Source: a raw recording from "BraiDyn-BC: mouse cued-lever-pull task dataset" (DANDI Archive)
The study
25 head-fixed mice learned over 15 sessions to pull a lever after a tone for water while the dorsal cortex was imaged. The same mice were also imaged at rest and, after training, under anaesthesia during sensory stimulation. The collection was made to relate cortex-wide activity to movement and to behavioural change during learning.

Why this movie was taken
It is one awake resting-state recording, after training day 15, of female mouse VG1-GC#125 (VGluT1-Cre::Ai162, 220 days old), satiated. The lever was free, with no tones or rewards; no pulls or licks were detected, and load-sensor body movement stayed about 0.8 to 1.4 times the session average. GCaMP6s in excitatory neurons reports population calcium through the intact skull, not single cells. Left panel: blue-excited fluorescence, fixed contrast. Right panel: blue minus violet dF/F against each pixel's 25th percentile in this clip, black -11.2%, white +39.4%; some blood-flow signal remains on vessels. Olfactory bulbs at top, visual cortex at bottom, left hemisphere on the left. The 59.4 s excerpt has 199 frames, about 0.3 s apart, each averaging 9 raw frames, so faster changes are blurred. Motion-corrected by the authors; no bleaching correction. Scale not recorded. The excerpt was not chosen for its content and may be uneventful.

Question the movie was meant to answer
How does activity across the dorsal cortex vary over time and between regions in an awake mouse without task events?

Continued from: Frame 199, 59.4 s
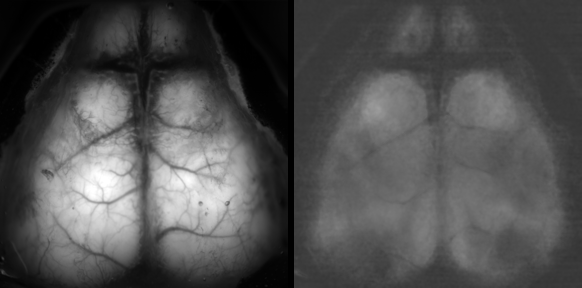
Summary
Dorsal cortex acts as a set of linked bilateral networks. Callosal and thalamic connections probably keep the hemispheres matched, while arousal and small movements may change overall gain. Excitatory neurons begin in a widespread lull (0.0 s), then shift between an anterolateral frontal and lateral somatosensory pattern (2.4, 12.6 s) and a posteromedial one (5.4, 7.8, 18.0, 27.9 s). Firing also rises or falls across front and rear together: a frontal surge with posterior recovery at 13.2 s, withdrawn by 13.8 s, and surges added to posterior activity at 28.2, 33.3 and 45.3 s.

Visual cortex often departs from both patterns, bursting at 26.4 s, staying above baseline in every frame from 37.2 to 46.5 s, and bursting again at 55.5–56.4 s while somatosensory cortex is silent. The clip ends with two anterolateral ignitions (58.2, 59.1 s), the second spreading across the frontal lobes and already fading at 59.4 s while medial cortex holds. Many switches take 0.3–0.9 s. The olfactory bulbs follow no single cortical pattern.

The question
This movie answers partly. Without task events, activity varies strongly within a second and differs by region, but matching areas of the two hemispheres stay similar (correlations 0.95–0.99). Frames at 13.2, 27.9 and 38.7 s show frontal, posterior and visually weighted states; 0.0 s shows near-global quiet. Anterior and posterior areas oppose each other at 12.6 and 27.9 s but rise together at 28.2 and 36.0 s. Over the whole clip anterolateral cortex is weakly opposed to retrosplenial cortex (correlation -0.24), whereas the two rise together in a task recording of this mouse and in another resting mouse, so opposition is not obligatory. The movie cannot settle the causes: recorded body movement stays near its usual level and does not follow mean cortical activity in 2 s averages (correlation -0.11), but pupil, face and breathing are not shown. Averaging over 0.3 s hides fast order, some blood signal remains, and one minute from one mouse gives no frequencies. Skull and vessel edges shift by up to 0.3 pixel with the activity, mostly an alignment residue, so they are no evidence of movement. Each pixel's own baseline also prevents comparing absolute firing between areas.

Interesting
1. Compact parietal-somatosensory patches recur at the same sites (2.7, 21.6, 28.8, 36.0, 51.3 s), sometimes stronger on the left (20.4, 45.0 s), as does a farther-lateral pair (19.8, 25.2, 52.2 s). Activity around lever pulls in this mouse peaks close to the first pair, so limb or nearby body cortex is plausible, though licks and posture change then too. Recurrence is fairly certain, identity is not. Register them to this mouse's sensory-stimulation maps and align them with paw video or limb EMG.

2. An anterolateral core outlasts or precedes broader frontal surges (15.6–16.5, 29.4–33.0, 54.3, 58.2 s). It may be a licking- or face-related premotor circuit joined by a second drive. In this mouse's task recording, lick and lever bouts raise core, medial frontal and lateral cortex together, so they do not isolate it. Confidence is moderate for the pattern, low for function. Test with face video and pupil records across sessions, then by silencing the core or its thalamic input.

3. The bulbs run on their own schedule: they brighten during cortical lulls (0.0, 11.7 s), stay raised through frontal surges and troughs from 50 s, and peak at 57.0 s while frontal cortex is low. They do not systematically rise when frontal firing collapses. Sniffing or descending control might explain this; confidence in a cause is low. Record nasal airflow and compute lagged correlations over many clips.

